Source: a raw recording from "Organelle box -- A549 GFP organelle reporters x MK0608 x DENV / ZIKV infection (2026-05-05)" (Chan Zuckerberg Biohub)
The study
Live A549 human lung adenocarcinoma cells carrying one GFP organelle marker and one mCherry virus reporter are filmed with or without dengue or Zika virus, and with the antiviral MK-0608, which blocks viral genome replication, or its solvent DMSO.

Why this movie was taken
It is one of many fields in a condition-by-condition collection, not chosen for what it shows. This field (well G3) is uninfected and has 30 µM MK-0608; the same marker was filmed uninfected with DMSO and Zika-infected with DMSO. Top left: GFP-tagged G3BP1, a stress granule marker (maximum projection, perhaps not the cells' full depth). Top right: label-free phase, one plane. Bottom left: mCherry pAL17, a Zika translocation sensor; from general knowledge, such sensors are anchored in the endoplasmic reticulum and move into the nucleus when cut by the viral protease. Bottom right: merge, GFP green, mCherry magenta. Spinning-disk confocal, 0.353 µm per pixel. Four frames, at 0, 6, 12 and 18 h after the first, so cells can move, divide or detach unseen. Contrast is fixed, gamma 0.7; bright parts can saturate. Bleaching, drift and focus are uncorrected.

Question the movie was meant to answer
In uninfected cells given MK-0608, do G3BP1 distribution, sensor location, or cell number and shape change over 18 h, and if so how?

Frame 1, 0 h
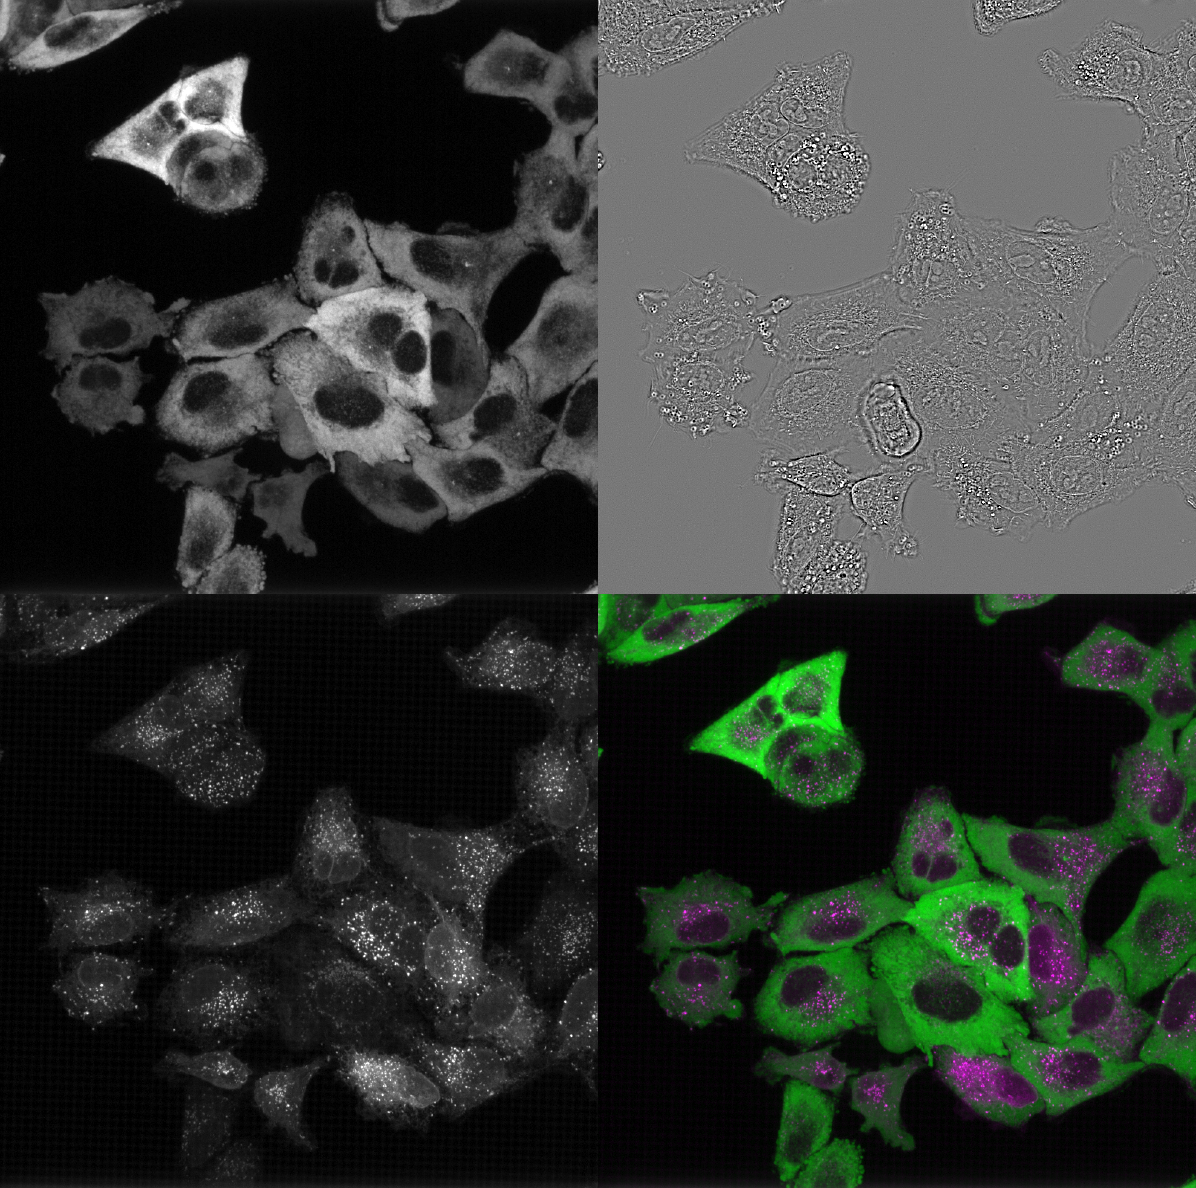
These A549 cells form a patchy epithelial sheet, and each carries two readouts. G3BP1 is a cytosolic RNA-binding protein. In other work, when stress stalls translation and ribosomes release mRNA, G3BP1 condenses with that RNA into stress granules. The pAL17 sensor should stay tethered to the ER unless Zika protease cuts it and frees mCherry to enter the nucleus. MK-0608 is a nucleoside analogue aimed at the viral polymerase; with no virus here, the field tests whether the drug alone stresses cells, shifts the sensor or limits growth.

The cells look largely unstressed by the G3BP1 criterion: it is spread through the cytoplasm and mostly excluded from nuclei, with at most a single speck in some cells. Its level differs greatly between neighbours, probably reflecting uneven transgene expression. The sensor gives a weak cytoplasmic haze plus many puncta, often clustered beside the nucleus. These could be lysosomes holding acid-resistant mCherry, or sensor aggregates. Many nuclei show a thin sensor rim, as expected for an ER protein that also reaches the nuclear envelope. They also carry a faint haze, about 0.9 times the diffuse level just outside the nucleus, so nuclei are not empty at baseline, although out-of-plane ER may contribute. Two sensor-rich, low-G3BP1 cells simply make this haze more obvious.

Most cells are spread and attached, several appear multinucleate, and some are vesicle-rich. One compact, refractile, slightly waisted cell is filled by G3BP1 with no nuclear gap, so it is probably in mitosis, though a dying cell is possible. In the isolated group, a round cell with its own nucleus seems to lie inside or on top of another, pressing the neighbouring nucleus into a crescent. Crescent nuclei mark cell-in-cell structures in other work (PMC10907354), but overlap in the projection could look the same.

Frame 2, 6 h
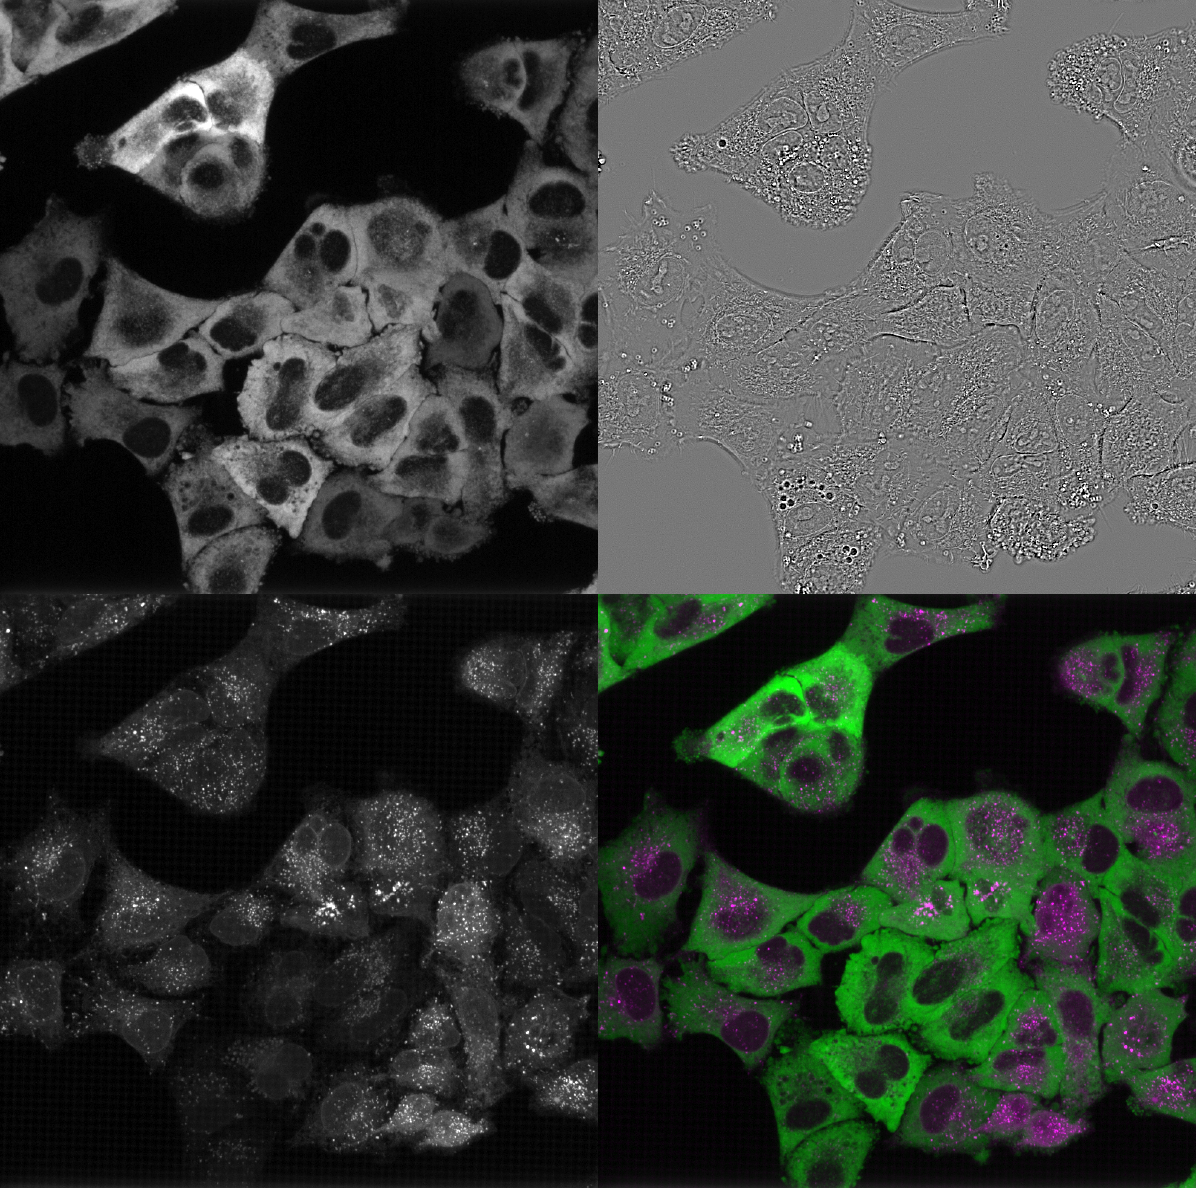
The cells keep moving and probably dividing with the drug present: the sheet is more crowded, the gap on its right side has closed, and a spread cell now joins the isolated high-G3BP1 group. Two small neighbours in mid-sheet have matching G3BP1 levels and bright, clumped sensor puncta beside small, poorly G3BP1-excluding nuclei. They are probably recent daughters that inherited clustered vesicles, perhaps from the bright, puncta-rich cell that stood there at 0 h. At the lower edge, the brightest sensor-rich, low-G3BP1 cell appears to have been replaced by two small matching cells, a second probable division. Mitosis itself was not caught, and migration also adds cells.

G3BP1 stays diffuse and cytoplasmic apart from isolated specks and one small cluster beside a nucleus, so there is still no clear stress granule response. The sensor's bright puncta remain outside nuclei, and the faint haze over nuclei is no stronger relative to the cytoplasm than at 0 h. The mid-sheet sensor-rich cell is still single and again bright over its nucleus, which suggests a persisting baseline rather than drug-driven translocation.

The refractile cell is gone. Two adjacent cells with similar G3BP1 levels and equally weak sensor now lie where it was, so it may have divided and re-spread. The two overlapping cells of the isolated group remain nested. Two cells at the lower edge now show round inclusions up to about 2.5 µm across, some excluding G3BP1, perhaps vacuoles or lipid droplets; focus may affect their contrast.

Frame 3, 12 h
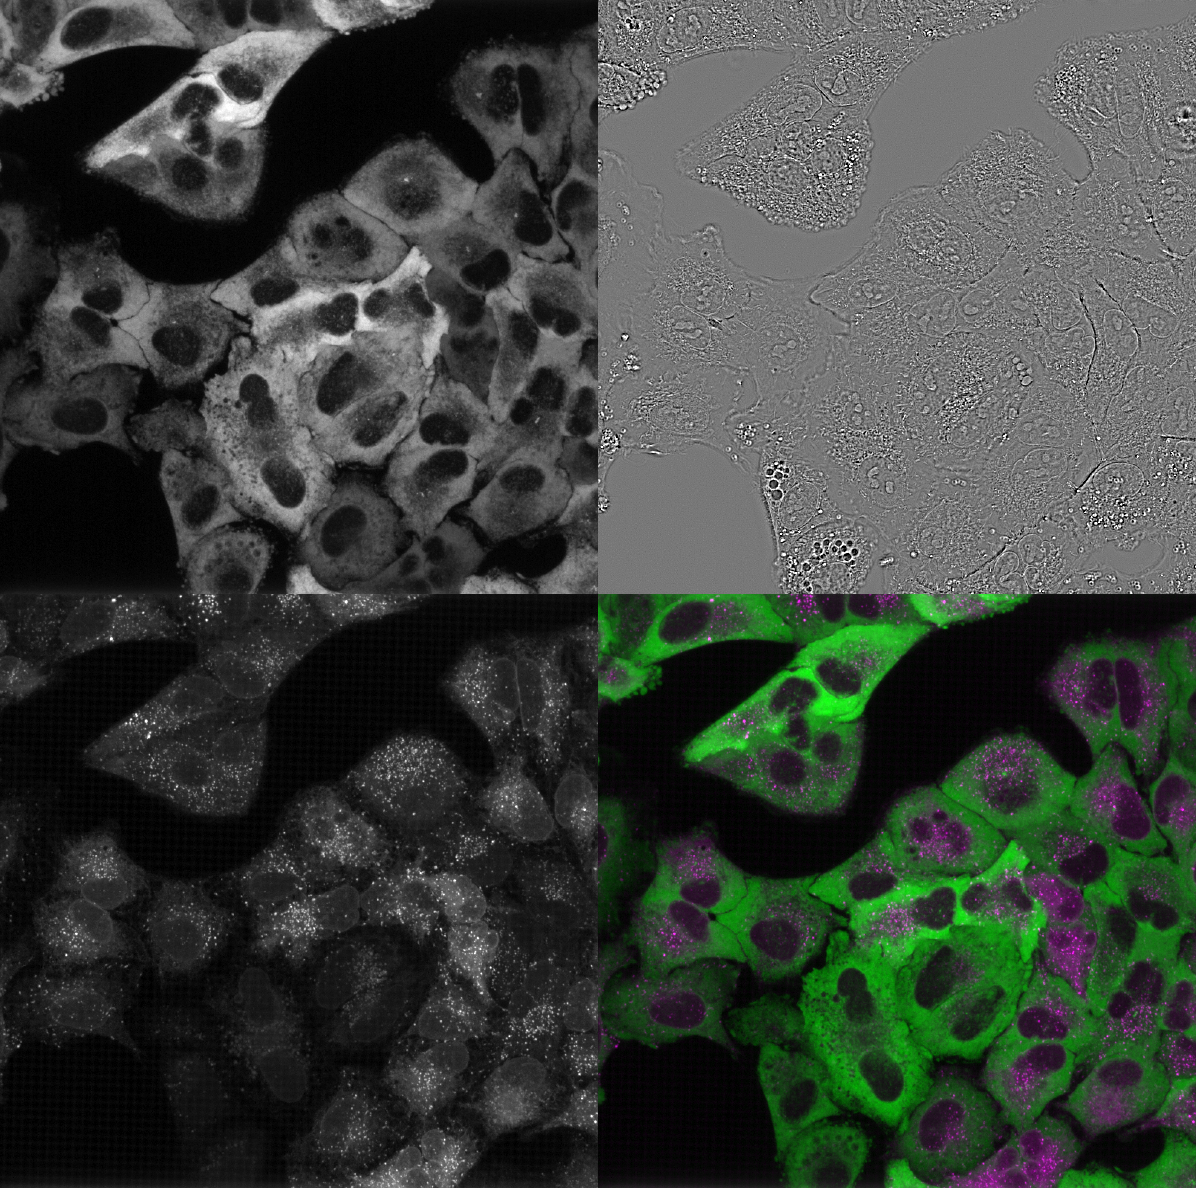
The sheet is still cycling and rearranging at 12 h, so the drug has not stopped these cells from spreading or, probably, dividing. The two small mid-sheet neighbours now have larger nuclei that exclude G3BP1, and their clumped sensor puncta have dispersed. This supports the reading of recent daughters rebuilding interphase nuclei and redistributing vesicles. Beside them, the single low-G3BP1, sensor-rich cell has probably been replaced by a matching pair. If so, it divided and passed on both expression levels, including the brighter sensor haze over the nuclei, again more like a cell-specific baseline than a drug response.

G3BP1 stays diffuse; the few isolated specks, mostly one or two beside a nucleus, fall short of a stress granule response. The sensor shows no general move into nuclei: across the field its diffuse level over nuclei is still about 0.9 times that around them.

The round inclusions at the lower edge have enlarged, the largest to about 3.5 µm, and cluster more. A large cell nearby is now riddled with small G3BP1-free holes, some of which one cell there already had at 6 h. It contains a dumbbell-shaped and an oval nucleus with no visible boundary between them, where two cells with a clear border lay before. Those two may have fused, or be sisters whose division failed late, but overlap could also hide a border. Vacuole swelling or lipid storage could explain the holes, but only the DMSO control can tie them to MK-0608.

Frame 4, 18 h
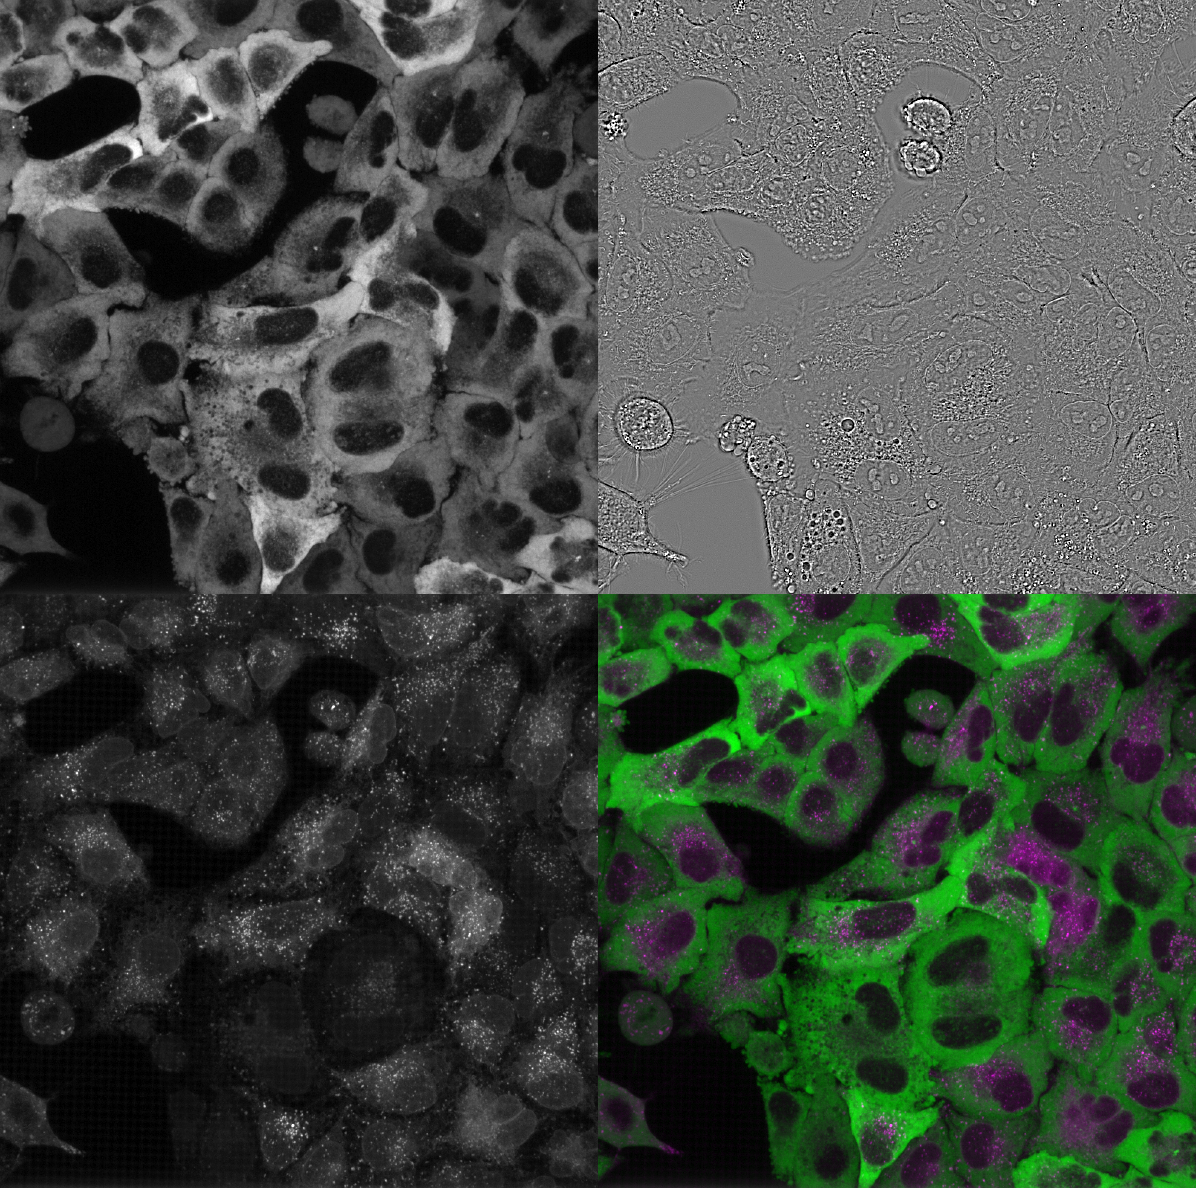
The cells are still entering and completing division after 18 h in the drug, now with direct candidates. At the free edge, a single round, refractile cell has G3BP1 filling it apart from a faint central patch, as expected once the nuclear envelope breaks down and only chromosomes exclude it. Sensor puncta ring the same patch, and thin retraction fibres still tie the cell to its surroundings. In the remaining gap, two touching round cells with matched G3BP1 and sensor levels are probably new daughters yet to re-spread, though one has a bumpy surface and death cannot be excluded. Scattered sensor puncta in these cells are therefore not evidence of translocation. Crowding has increased and the gap has narrowed, through migration as well as division.

G3BP1 otherwise stays diffuse, with specks but no stress granule response. The sensor-rich pair keeps its bright nuclear haze. Many other nuclei carry a fainter one, close to the diffuse level around them as at 0 h, so the field still shows no translocation.

The large two-nucleus cell remains full of G3BP1-free holes, with clearer vesicles in phase. At the lower edge, cells holding clusters of round inclusions remain spread, so vacuolation has not made them detach. Just above them, a small rounded cell with a few inclusions touches a blebbed body, and these may be dying. Overall, the drug causes no obvious growth arrest or granule response; its role in vacuolation needs the DMSO control.

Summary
G3BP1 stays dispersed in the cytoplasm unless stalled translation releases mRNA with which it condenses into stress granules. The pAL17 sensor should stay on the ER until viral protease frees it. Neither switch visibly trips in this uninfected, MK-0608-treated field. At 0 h, A549 cells form a patchy sheet with very uneven G3BP1 levels; the sensor is in puncta outside nuclei plus a diffuse haze that also covers nuclei. One refractile cell is probably in mitosis. By 6 h the sheet is more crowded, with two small mid-sheet cells that are probably recent daughters, and a sensor-rich lower-edge cell appears to have become a matching pair. By 12 h the mid-sheet daughters' nuclei have enlarged and their sensor clumps have dispersed, while a second sensor-rich, low-G3BP1 cell has probably become a pair. At 18 h a round, refractile edge cell looks mitotic, and two touching round cells in the gap look newly divided. Round inclusions are clear at the lower edge by 6 h and enlarge by 12 h, from about 2.5 to 3.5 µm; their bearers are still spread at 18 h, beside a rounded cell and a blebbed, possibly dying body. Separation of daughters always fell between frames.

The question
The movie answers this largely for this field. G3BP1 stays diffuse: isolated bright specks number 11–21 per frame, within the 11–30 of three uninfected DMSO fields, whereas in one Zika-infected DMSO field they rise from 17 to 182. The sensor does not move into nuclei: its diffuse level over nuclei stays 0.9–1.0 times that around them, as in the DMSO fields, while the infected field rises from 0.9 to 2.5. Cell-covered area grows from about 46 to 80% and counted nuclei roughly double (about 40 to 79, an approximate count), through probable division plus migration. DMSO fields also fill in, from 47–61% to 74–77% covered, so there is no sign of strong growth arrest. Cells become more tightly packed, and some gain vacuoles (6–18 h). Sparser round inclusions also occur in DMSO fields, so vacuolation is not unique to the drug; whether the drug increases it needs replicate wells. Gaps of 6 h could hide transient granules, rounding or death.

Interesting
1. Some cells develop round, G3BP1-excluding inclusions (6–18 h), while most do not. These could be swollen endolysosomes or stored lipid. That they are real is fairly sure; their identity and any link to the drug are not. Stain for LAMP1 and neutral lipid across MK-0608 doses and DMSO.

2. Several cells have two or more nuclei or nuclear lobes, some already at 0 h. One large, hole-filled cell with two nuclei (12–18 h) lies where two bordered cells stood at 6 h, and in the isolated group one round cell seems nested in another (0–6 h). Cell fusion, late failure of cytokinesis, entosis or simple overlap could explain these. Multinucleate cells also appear in DMSO fields. I am confident of multinucleation in the clearest cells, but not of its cause. Image DNA and membrane in depth every few minutes, with and without drug.

3. Several cells carry one or two small G3BP1 specks near the nucleus, in all four frames and also in DMSO fields. They could be small RNA condensates, overexpression aggregates or a centrosome-associated pool; confidence is low. Co-stain for poly(A) RNA, endogenous G3BP1 and pericentrin, and test whether cycloheximide dissolves them.

